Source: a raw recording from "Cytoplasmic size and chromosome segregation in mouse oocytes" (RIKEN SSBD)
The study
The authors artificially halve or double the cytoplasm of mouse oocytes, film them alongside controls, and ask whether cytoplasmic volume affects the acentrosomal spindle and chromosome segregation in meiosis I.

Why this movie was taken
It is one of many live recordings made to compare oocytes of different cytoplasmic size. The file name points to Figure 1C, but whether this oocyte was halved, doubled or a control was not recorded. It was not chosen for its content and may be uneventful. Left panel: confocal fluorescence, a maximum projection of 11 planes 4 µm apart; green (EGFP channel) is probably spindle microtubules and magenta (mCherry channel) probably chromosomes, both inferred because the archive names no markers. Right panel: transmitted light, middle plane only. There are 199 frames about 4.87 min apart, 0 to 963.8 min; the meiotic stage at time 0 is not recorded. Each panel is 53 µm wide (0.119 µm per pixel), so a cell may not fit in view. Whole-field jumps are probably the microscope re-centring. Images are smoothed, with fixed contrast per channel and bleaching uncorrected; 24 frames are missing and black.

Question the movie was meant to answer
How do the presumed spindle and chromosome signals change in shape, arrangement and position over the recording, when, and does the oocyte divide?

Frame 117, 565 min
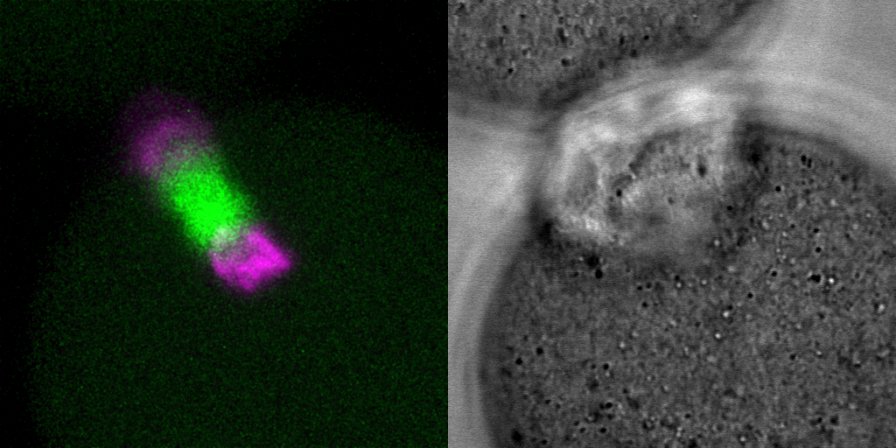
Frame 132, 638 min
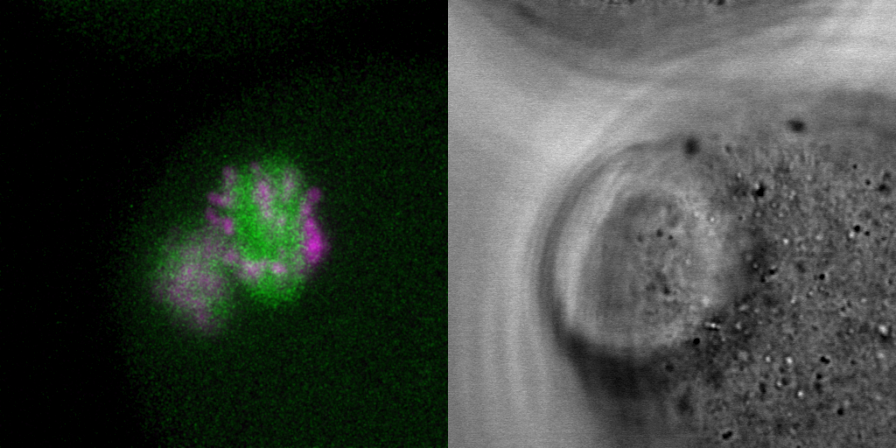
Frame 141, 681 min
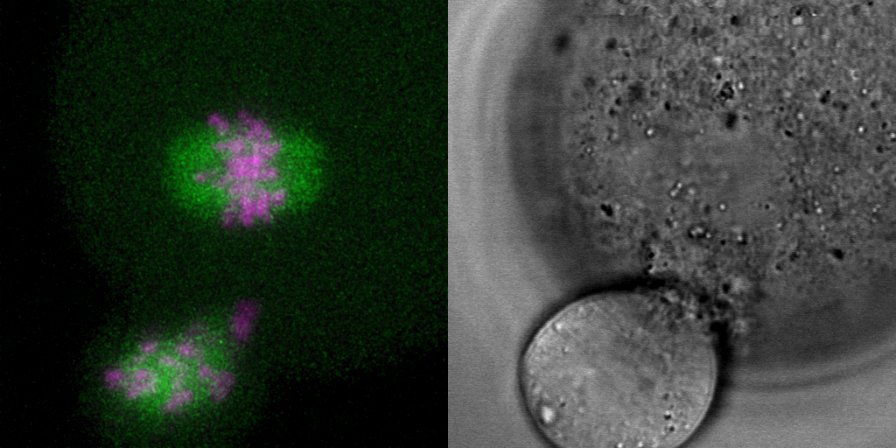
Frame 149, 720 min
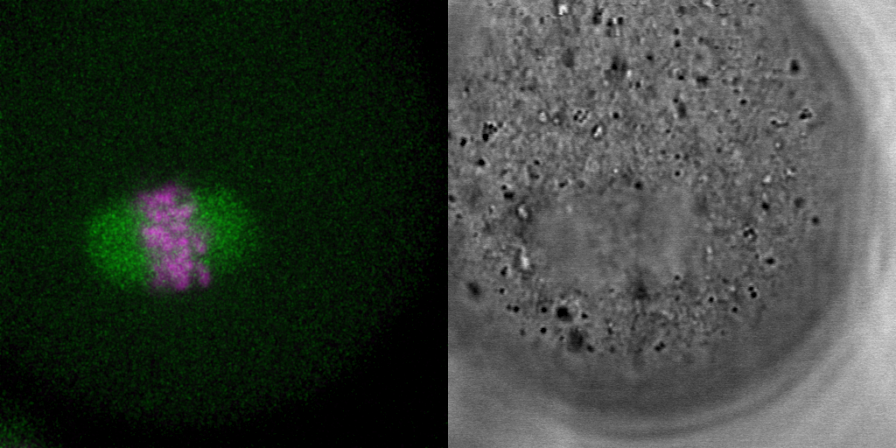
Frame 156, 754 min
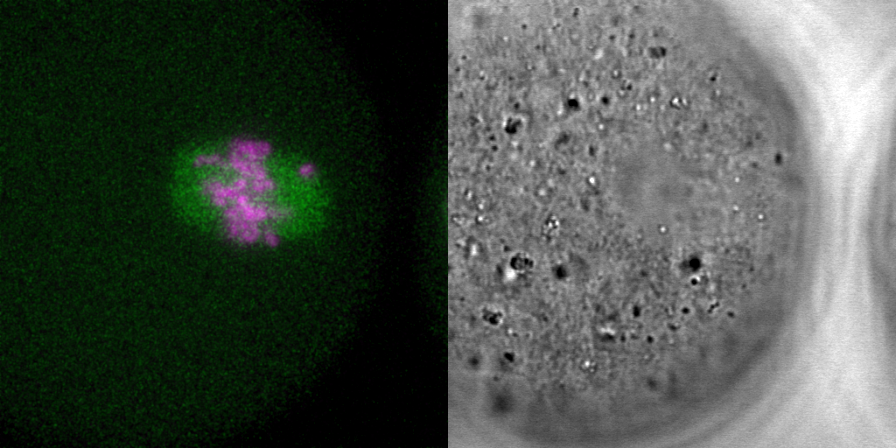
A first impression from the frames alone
The polar body builds its own microtubule array and acts as a tiny-volume meiosis II comparison. Seen: from 657 to 686 min the polar body, about 24 µm across, holds separate condensed chromosomes in a compact microtubule mass. Its marker brightness is close to that of the oocyte spindle, and the mass looks elongated at 686 min. The oocyte meanwhile makes an aligned spindle about 19 µm long, whereas polar body chromosomes look scattered through the mass. Inference: both compartments come from the same cytoplasm and genome, so this is a natural test of how spindle assembly behaves at a volume of only several percent of the oocyte's. The study's question about cytoplasmic size could be extended this way. Unequal inheritance of components may matter as well as volume, and blur limits any reading of bipolarity.

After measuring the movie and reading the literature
Polar body regains microtubules; size effect unproven
In one mouse egg the small discarded cell kept condensed chromosomes and regained a dense microtubule mass after pinching off, without lining the chromosomes up during about 35 minutes in which the egg's own did, but the only comparable polar body in another movie looked different, so cell size cannot be named as the cause.

The size claim cannot be tested with these movies, and the scattered layout did not repeat in the one comparable polar body (PB). What remains is narrower.

After meiosis I a mouse oocyte reassembles a spindle without interphase. The first reader saw that the discarded PB also holds condensed chromosomes in microtubules. In L22 this is true. Anaphase starts near 535 min. From 655 to 686 min the PB (22-24 µm, about 6% of the oocyte's volume by estimate) contains separate chromosomes in a mass of 78-110 µm2, with brightness 0.77-1.24 times the oocyte spindle's.

Chromosomes spread as widely as the microtubules: ratio 0.99-1.11 in 8 of 8 frames, against 0.43-0.59 in the oocyte. Four mask settings agree. Could the projection hide a plate seen end-on? Among 57 later oocyte spindles, freely rotating, only 2 reach 0.82 in every direction, while the PB always does. This is unlikely, not excluded.

Does the PB build its array? The mass is continuous with the telophase half-spindle. But green relative to chromosome signal climbs from 0.89 at frame 128 to 1.60 at 135 with chromosome signal flat, then stops. In L16 the share of green on the outer side of the PB chromosomes grows from 0.01 to 0.41 in five frames. Regrowth or rearrangement after telophase is therefore seen in 2 of 2 ordinary PBs. That it comes from local nucleation, or from M-phase kinase, is inferred. Defocus at frames 128-132 and thresholding limit the size of the L22 rise. Later brightening, 135-142, is mostly focus.

Evidence against the reader: elongation at 686 min is slight (1.30), and earlier elongation includes a tail toward the oocyte. In L16, at 119-134 min after anaphase, PB chromosomes form a bar that is loosening (0.46, 0.52, 0.68), unlike L22's scatter at 117-151 min. Bar may mean telophase plate or brief metaphase. L18 does not divide. L27 is abnormal. The source abstract reports that smaller cytoplasm aids biorientation, opposite to what a simple extension to L22 would give. The L22 PB may only be slower, and it leaves view after frame 144.

The nearest opened paper, PMC3179692 (excerpts), reports that chromosomes induce spindle formation. Chromatin-driven assembly in a PB is an expected extension. New here is only this paired time course in one cell. The full source paper was unavailable and the ten searches found no first-PB study, so absence from print is weak evidence.

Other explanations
1. PB merely slower, still in prometaphase. A version of the main reading, not separable: the oocyte also showed ratios of about 1.2 at frames 129-130 before aligning, and the PB is lost before it could catch up.
2. Decaying anaphase remnant (about 10%). For: physical continuity; plateau after 135. Against: green/red nearly doubles, L16 outer cap grows.
3. Metaphase plate seen end-on (about 4%). Against: among 57 later oocyte-spindle objects, which rotate freely, the median ratio is 0.56 and maximum 0.93; only 2 of 57 reach 0.82 in every direction, in separate frames; the PB does so in 8 of 8. A thick projection of 4 µm planes still prevents certainty.
4. Focus or projection artefact (about 8% for the rise, near zero for the mass). Chromosomes control for focus, but not for colour-dependent blur or threshold subtraction.
5. Volume as the cause of disorder: untested. The source abstract says smaller cytoplasm improves pole focusing and biorientation, so L22 runs against a simple extension. Unequal inheritance fits equally.

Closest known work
Nearest opened: PMC3179692 (keyword find only; abstract passage seen). Same: mouse chromosomes induce spindle formation independently. Differs: its abstract concerns the oocyte cortex and polar body extrusion; no array inside a first PB was found in the passages. Left as new: a time course of one first PB regaining microtubules around condensed chromosomes beside its oocyte, n=1, with L16 as partial support.
PMC4418673 (not opened, abstract): direct entry to meiosis II with rapid spindle reassembly, oocyte side.
PMC7253481 (opened, keyword find; abstract): MII cytoplasm and bipolarisation in oocytes; no PB passage beyond reference titles.
PMC4757572 (opened, no matching passage): nuclear-cytoplasmic volume balance and spindle length.
PMC12800424 (opened at keywords): halved and doubled cytoplasm at MII and in embryos.
PMC6168559 (opened at keywords): post-anaphase spindle migration and PB size; bears on L27.
From memory only, a lead: older work describes first PBs with condensed or scattered chromosomes, some with spindles.

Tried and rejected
- My own first conclusion that no build-up is seen: based only on frames 135-142; extending to frame 128 reverses it.
- Late brightening (135-142) as further growth: not supported, chromosomes brighten too (summed red 12 to 16, green 25 to 29). However, relative to the oocyte the PB's green/red rises from 0.96 to 1.34, because the oocyte's falls; unexplained.
- Elongation as bipolarity: rejected.
- Scatter as a general small-volume trait: not supported by L16.
- L27 as a replicate: rejected. Its whole anaphase figure appears in a small cell at frames 129-130, which divides evenly, fuses again, and keeps a disordered array (ratio 0.72-1.14). A tracking jump was not excluded, and the chromosome number is double.
- Not used: merged masks in L22 131-134 and L16 156-157; edge-touching 143-144; hand-guessed L16 positions in frames 144-147.

